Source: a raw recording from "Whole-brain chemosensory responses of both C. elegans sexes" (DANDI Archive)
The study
The authors hold adult C. elegans hermaphrodites and males (NeuroPAL strain with GCaMP6s in all neuronal nuclei) in a U-shaped microfluidic trap, flow food, pheromone, odour, salt, osmotic and toxic cues past the nose in random order (15 s each, then 45 s of buffer), and compare responses across the brain between the sexes.

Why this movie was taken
It is one of many such recordings, not chosen for what it shows, and may be uneventful. One adult hermaphrodite receives 1 uM ascr#3, a pheromone, from 15.0 to 30.1 s, with buffer before and after; this is its first presentation in the recording. Left panel: head on the right (nose up), tail on the left, mid-body out of view; green is GCaMP6s (brighter means more calcium), magenta a calcium-insensitive red marker of neuronal nuclei. Small specks along the body can be gut autofluorescence. Right panel: the same head enlarged 2x, GCaMP6s alone in gray. Spinning-disk volumes, each plane smoothed, maximum projection of 23 planes, so nuclei at different depths can overlap; 160 frames about 0.38 s apart, 0 to 59.77 s; 0.4 µm per pixel (left panel). Contrast is fixed; motion and bleaching are uncorrected. No neurons are labelled.

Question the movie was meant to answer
Does GCaMP6s signal in head or tail neurons change in relation to the pheromone pulse, and if so where and when?

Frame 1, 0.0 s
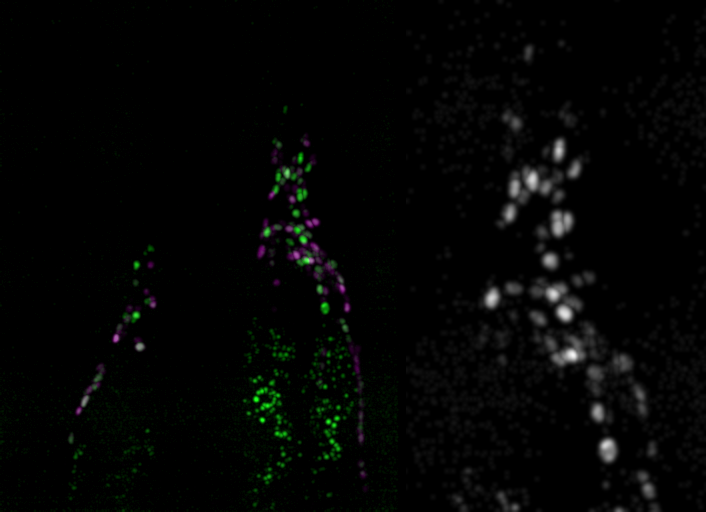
This adult hermaphrodite's nervous system, 302 neurons in all, is seen here at its two ends. Head neurons cluster in ganglia around the pharynx and nerve ring, the main synaptic neuropil, and a file of motor neuron nuclei runs back from them, probably along the ventral nerve cord. The tail has its own smaller ganglia. GCaMP6s sits in the nuclei, so each spot reports calcium that follows the cell's electrical activity with some delay, while the neurites and synapses stay unseen.

Amphid sensory neurons send ciliated dendrites to the nose, where receptors bind chemicals, and pass signals through interneurons to motor circuits. Ascr#3 is a secreted ascaroside pheromone. In other work, hermaphrodites detect it largely through ADL, which promotes avoidance, with ASK also contributing and the RMG hub modulating the response. The pulse at 15 s tests whether such cells, or any downstream, change their calcium.

The worm is now in buffer, so this is baseline. GCaMP6s is already uneven: a few nuclei around and behind the presumed nerve ring are bright, most neighbours are dim, and several tail nuclei are also bright. Tonic activity or unequal reporter expression could explain this; one frame cannot separate them. The specks flanking the midline behind the head are probably gut granules.

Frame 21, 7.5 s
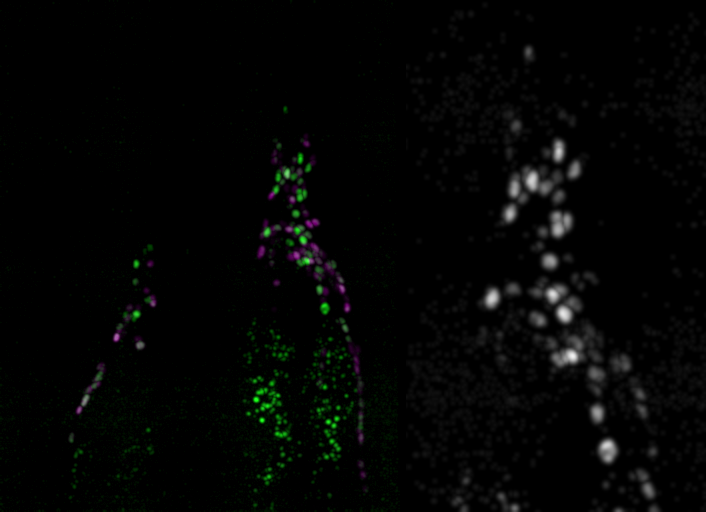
The hermaphrodite's head and tail neurons hold a nearly steady baseline in buffer. The brightest nuclei around and behind the presumed nerve ring keep their rank and brightness, as do most of the main tail nuclei, and none shows a clear transient. This steadiness fits sustained calcium or high reporter expression in those cells better than brief bursts of activity, but it still cannot tell the two apart.

One bright tail nucleus is an exception: it loses about a fifth of its GCaMP6s signal by 7.5 s while its neighbours hold, so its calcium may be decaying from earlier activity. A few dim head nuclei also fade, near the nose and behind the nerve ring. The recording had already run for nearly three minutes, so onset of light or flow is an unlikely cause. Slow recovery from an earlier cue is possible, and a small depth shift could add to it.

Nuclei barely move, so a pheromone response should stand out against this background. Any cell that is already bright, however, may have less room to show a rise.

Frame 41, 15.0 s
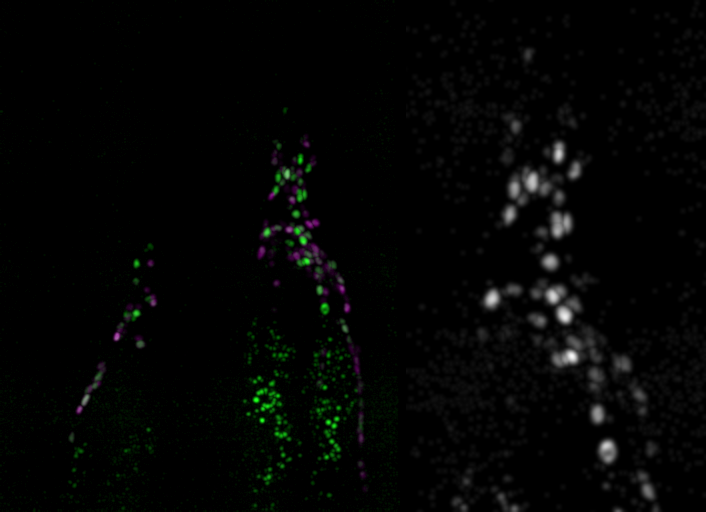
Most of the hermaphrodite's neurons stay at rest through the last half of the buffer period, and none is rising as ascr#3 is switched on. The bright nuclei in the head ganglia and in the file behind them keep their brightness and rank. Fifteen seconds without a burst strengthens the case for sustained calcium or high reporter expression in these cells.

The baseline is not silent, however. One small nucleus among the cells behind the presumed nerve ring loses more than half of its signal between 7.5 and 15 s, and the fading tail nucleus is now about a third below its starting level. Neighbouring nuclei and the gut granules hold steady, so bleaching is an unlikely cause; some neurons are probably lowering their calcium before any pheromone arrives. The probably ventral file has faded only slightly.

No response is expected yet. Ascr#3 must reach the nose and bind receptors on amphid cilia. Avoidance of ascr#3 through ADL depends on the TRPV channel OSM-9 in other work [PMC11269235], and calcium must then rise in the nucleus before GCaMP6s brightens. This frame therefore serves as the reference for the pulse.

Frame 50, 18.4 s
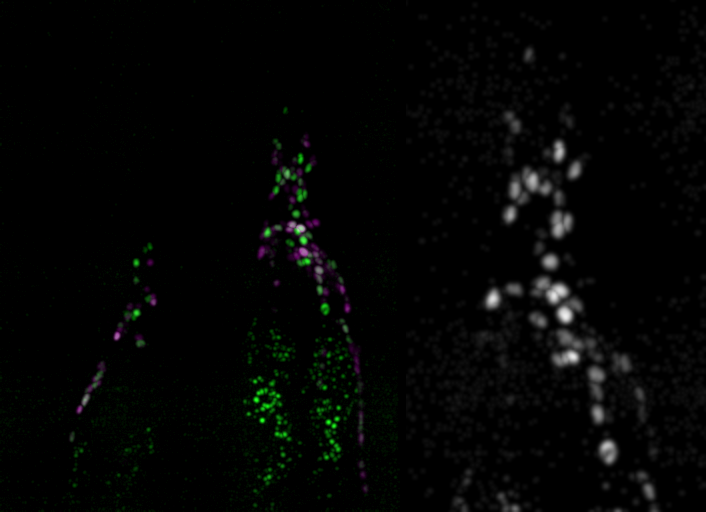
A small set of head neurons becomes active within the first seconds of the ascr#3 pulse, the first clear calcium rise of the recording. Nuclei packed around an already bright cell behind the presumed nerve ring brighten, as do one slightly farther back and two in the file behind that. The one farther back is among the first, rising by about 16.2 s and nearly five times its baseline by 18.4 s; the ring-side cells are about half-way up near 18 s, and the file pair follows. Neighbouring nuclei hold steady and the head moves less than 0.3 µm, so a shift in depth is an unlikely cause.

Other neurons fall as these rise. Two small nuclei beside the ring-side group lose most of their signal, and two in the probably ventral file lose about a third, too abruptly among steady neighbours to be bleaching.

The timing fits a pheromone response, but nothing identifies these cells as ADL or ASK. The joint rise and fall could instead be a network switch: in restrained worms, AVA command and RME motor neurons change in opposition for long periods only weakly tied to stimulus onset [PMC13661047]. The tail neurons show no clear response.

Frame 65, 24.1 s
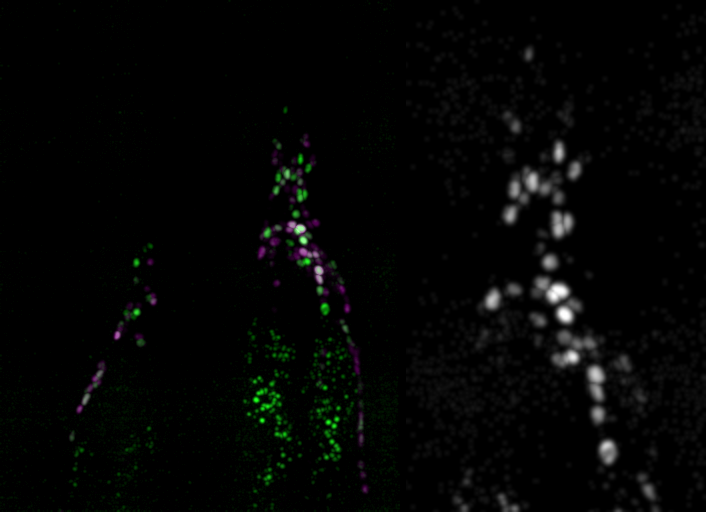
The active head neurons divide into a sustained group and a transient cell as ascr#3 continues. The ring-side cells gain most of their rise by about 21 s and then stay bright. The two nuclei in the file behind climb more gradually, to about four times baseline by 24.1 s, and a small nucleus between the groups roughly doubles. Nuclear GCaMP6s follows calcium slowly, so part of this ramp may be reporter delay. The nucleus farther back, among the first to rise, instead peaked near 20 s and has begun to fall, as an adapting sensory response or a brief interneuron burst would.

Meanwhile the two small nuclei beside the ring-side group are almost lost, and the probably ventral file fades further. Sustained rises beside lasting falls favour a network switch, perhaps toward a reversal-like state, while the transient leaves room for a cue-driven cell. The switch may still be spontaneous.

Most anterior head nuclei hold steady, though one small nucleus near the nose brightens briefly, peaking about 21 s. In the posterior file of the tail, one nucleus begins to rise from about 22 s while its neighbours stay level, a first hint that activity reaches the tail.

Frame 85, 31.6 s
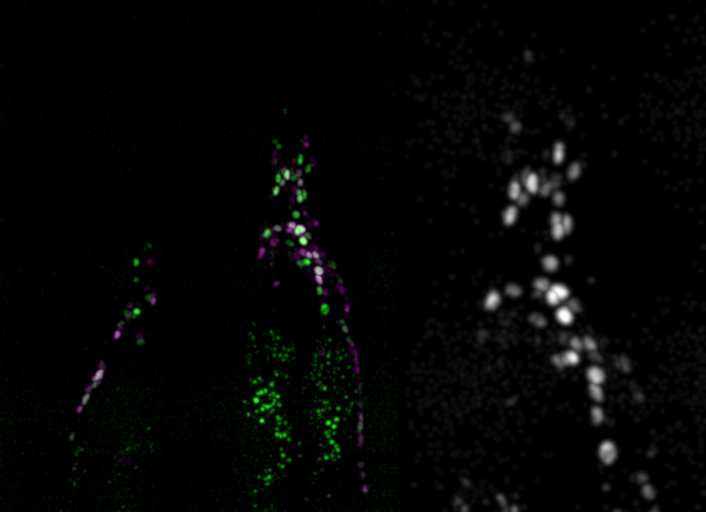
The sustained head neurons keep their calcium high to the end of the ascr#3 pulse, with little decay, and the activity spreads. The ring-side cells stay near their maximum and the two nuclei in the file behind have levelled off. Several more anterior head nuclei join gradually from about 25 s, with gains of roughly 10 to 50% by 31.6 s. The nucleus behind the ring-side group that rose at onset keeps only about a quarter of its rise. Its transient, largely confined to the pulse, looks like an adapting response, whereas the stable cells around it fit a persistent network state, perhaps reversal-like.

In the tail, one nucleus of the posterior file climbs to about twice its baseline and levels off by about 30 s. Its neighbours hold steady and the tail file drifts only about 0.1 µm in this interval, so this is probably a real calcium rise. Starting about 7 s after pulse onset, it probably reflects recruitment by descending signals rather than direct detection.

Buffer returned only 1.5 s ago, and slow nuclear GCaMP6s would hide a prompt drop, so most of this activity cannot yet be called pheromone-dependent.

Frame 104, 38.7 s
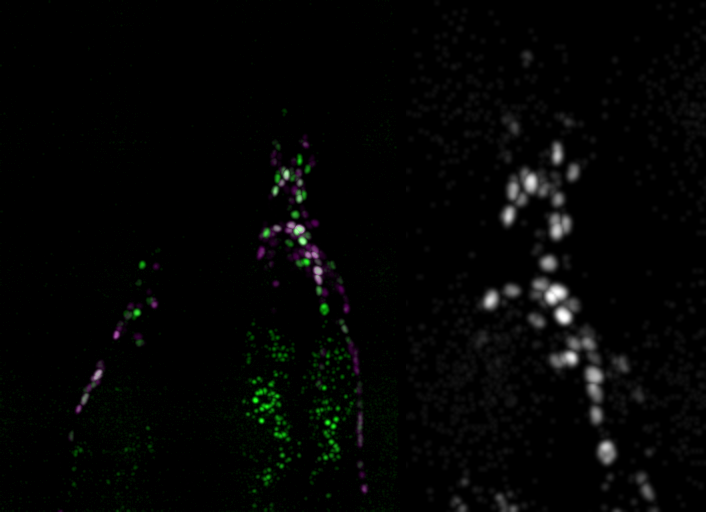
The sustained head neurons keep most of their calcium more than 8 s after buffer replaced ascr#3. The ring-side cells barely decline. Of the two nuclei in the file behind, one has lost about a fifth of its peak, mostly between 29 and 37 s, while the other still holds, so there is no joint offset. Persistence this long favours a self-sustaining network state, possibly reversal-like, that no longer needs the pheromone. Whether ascr#3 triggered it remains open after a single presentation.

A few cells do change near the offset. The nucleus whose transient began with the pulse is back at baseline by about 35 s. A small, dim nucleus just ahead of the file, which had darkened early in the pulse, recovers from about 33 s and slightly exceeds its old level. It may be a cell released when ascr#3 leaves, though the head shifted by about 0.25 µm at the same moment. Across the head, a nucleus beside the bright lateral one begins to brighten from about 36 s, a late recruit.

The tail tip swings by up to about 4 µm from 35 s, probably through a small muscle contraction, so its uneven fading is not good evidence of neural activity.

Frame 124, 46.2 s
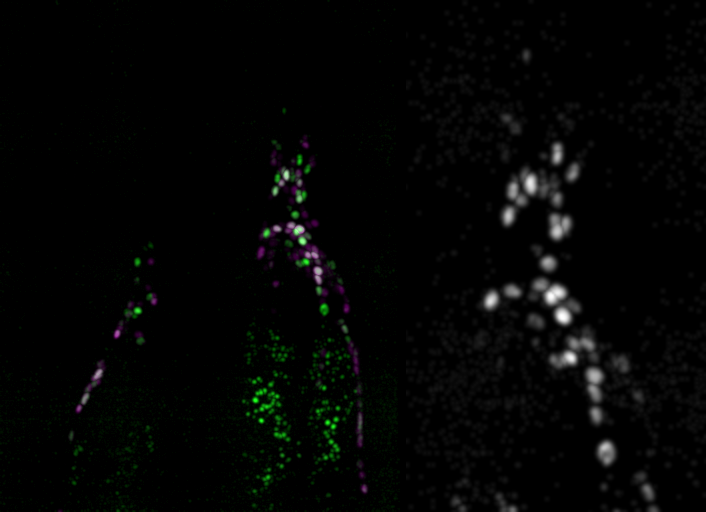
The head network stays in its "on" state 16 s after ascr#3 was removed. One unsaturated nucleus in the file behind the nerve ring is nearly level over this interval and the other loses about a tenth. The ring-side cells decline by 5 to 10%; few of their pixels are still clipped, so they are falling only slowly. A delay of this length is hard to blame on slow nuclear GCaMP6s alone, so a self-sustaining, possibly reversal-like state is more likely. Lasting receptor or modulatory signalling remains possible, and one trial still cannot show that the pheromone started it.

The late recruit across the head, beside the bright lateral nucleus, keeps brightening and is now about twice its pre-pulse level, so the network is still gaining a member while the earlier ones slowly decline. The small nucleus that recovered near the offset is dimming again.

The tail tip returns almost to where it was before its swing, within about 0.6 µm by 42.5 s, so the local contraction has relaxed. The tail nucleus that rose during the pulse stays near twice its baseline; no other tail neuron shows a rise separable from the motion.

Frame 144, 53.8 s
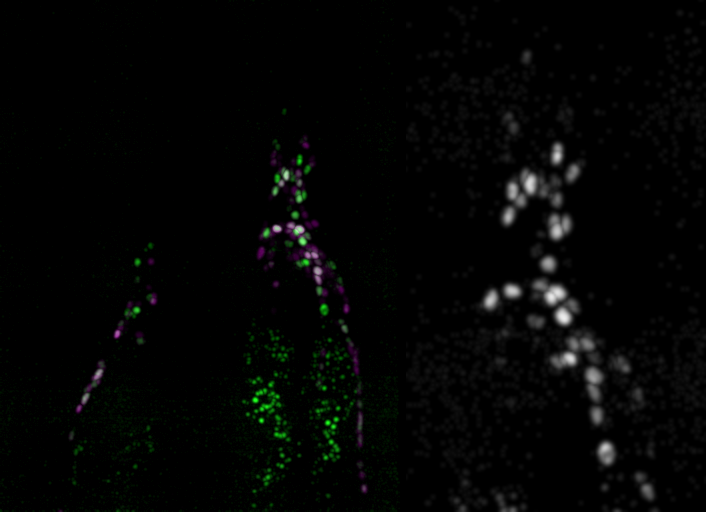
The head network stays "on" about 24 s after ascr#3 was removed, but it is decaying, while one more head neuron raises its calcium steeply. The two nuclei in the file behind the nerve ring lose 15 to 20% over this interval and the ring-side cells about 6%. The decay is slow enough that reporter clearance is an unlikely cause of the persistence, and bleaching may add a little.

The late recruit lies level with the ring-side group but across the head, beside a bright lateral nucleus. It had already climbed slowly to about twice its pre-pulse level; from about 51 s it rises steeply, to more than three times that level by 53.8 s. The lateral nucleus holds steady, so movement or a field-wide intensity change is unlikely. Two of the more anterior nuclei that had joined late fall by about 15% as it rises. A burst starting about 21 s after the pulse ended is hard to read as direct pheromone detection. Spontaneous activity, or recruitment through the network, is more probable, and the cell's identity is unknown.

The faint nuclei in the neighbouring, probably ventral file show no convincing recovery, so the network has not clearly switched back. The tail nucleus that rose during the pulse remains well above baseline.

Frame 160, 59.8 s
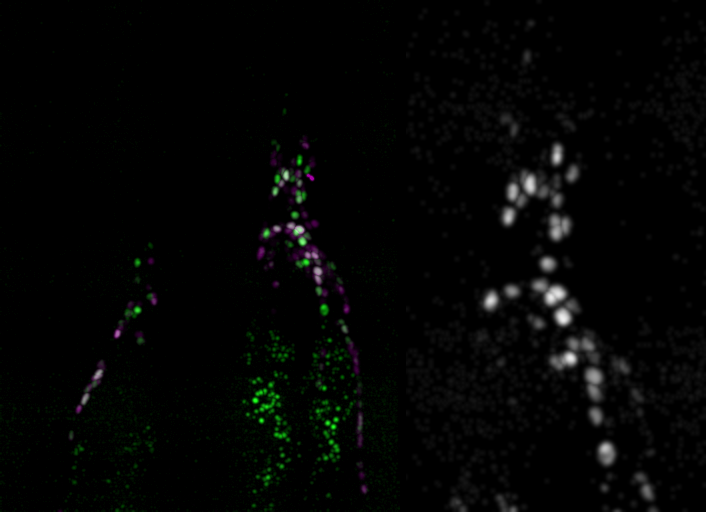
The late-active head neuron across from the ring-side group ends its burst: it peaks near 55 s, dims clearly by about 57 s and is back near its pre-burst level by 59.8 s, while the lateral nucleus beside it holds steady. That level is still about twice the pre-pulse baseline, so the cell fired a burst lasting several seconds on top of a slowly gained plateau. The burst was probably spontaneous or driven by the network.

Its fall shows that nuclear GCaMP6s can clear within seconds here, so slow reporter decay is unlikely to explain the plateau elsewhere. The nuclei behind the nerve ring still keep a little more than half of their rise nearly 30 s after ascr#3 ended, consistent with a persistent, possibly reversal-like state that is slowly running down. Other nuclei of the same file lost under a fifth over the minute, so bleaching explains only part of that decline.

Overall, most of the early risers outlast the pulse, but one cell behind the ring-side group rose at onset and was back at baseline within about 5 s of the offset, and one tail nucleus rose during the pulse and stayed up. One presentation cannot separate a pheromone trigger from a coincidental network switch.

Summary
The worm's amphid neurons sample chemicals at the nose and drive interneurons and motor circuits. Nuclear GCaMP6s reports their calcium with some delay. In buffer (0 to 15 s) bright head nuclei held steady, while one small head nucleus and one tail nucleus were already fading. Ascr#3 flowed from 15.0 to 30.1 s. From about 16 to 18 s, nuclei beside an already bright cell behind the presumed nerve ring, one slightly farther back, and two in the file behind brightened. Others fell together with these rises: small nuclei beside the ring-side group and two in the probably ventral file. The cell farther back peaked near 20 s and was back at baseline by about 35 s. The rest climbed until about 21 to 25 s or later, then decayed slowly, keeping a little more than half of their rise at 59.8 s. One tail nucleus doubled between about 22 and 30 s and stayed up, and several anterior head nuclei joined from about 25 s. One other head neuron climbed slowly from about 36 s and burst from about 51 to 58 s.

This lasting joint rise and fall fits a network state, perhaps reversal-like, but no identities are known. The supposedly calcium-insensitive marker changes in the same direction in most of these nuclei, often more strongly, here and in three other recordings from the dataset. The head moved only a fraction of a micrometre and gut granules stayed steady, so depth is an unlikely cause. Calcium signal may leak into that channel, or the two channels may be exchanged. In the latter case the timing stands, but the bright steady nuclei may show marker rather than calcium.

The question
The movie answers this partly. GCaMP6s changed in head neurons behind the presumed nerve ring and in the file behind them, starting 1 to 3 s after pulse onset; compare 15.0 s with 18.4 and 24.1 s. Most rises outlast the pulse (46.2 and 59.8 s). The clearest exception is the transient cell behind the ring-side group (compare 15.0, 20.3 and 35.7 s). The ventral-file fading was slight before the pulse (under a fifth) and mostly followed its onset. One nucleus in the posterior tail file rose about 7 s after onset. The onset timing is suggestive, but one presentation, unknown identities and changes that began before the pulse leave a spontaneous switch possible. In other recordings of the dataset, groups of nuclei also switch together outside the pulse, for example about 23 s after copper ended. In restrained worms, AVA and RME change in opposition for long periods only weakly tied to stimulus onset [PMC13661047].

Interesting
1. One cell was active mainly during ascr#3, while its neighbours stayed on for nearly 30 s more. The first could be an adapting cue response, the second recurrent activity or lasting modulation. I am fairly confident of both time courses, but unsure of the cause. Use NeuroPAL colours to identify the cells, compare repeated ascr#3 with buffer-only switches, and silence AVA or ADL.

2. One head neuron climbed slowly after the pulse, then fired a seconds-long burst about 21 s after it ended. It may be spontaneous or network-driven. I am fairly confident of the event, but not of its link to the pheromone. Identify the cell and count its bursts against stimulus timing.

3. Two tail nuclei changed lastingly. One lost about a third of its signal before the pulse and more than half by 24 s; one in the posterior file doubled during the pulse. Neighbours held steady, so calcium changes are likelier than depth, and the rise may reflect descending recruitment. Confidence in a calcium change is moderate, in a pheromone link low. Track them in 3D and test whether the tail rise follows each head switch.

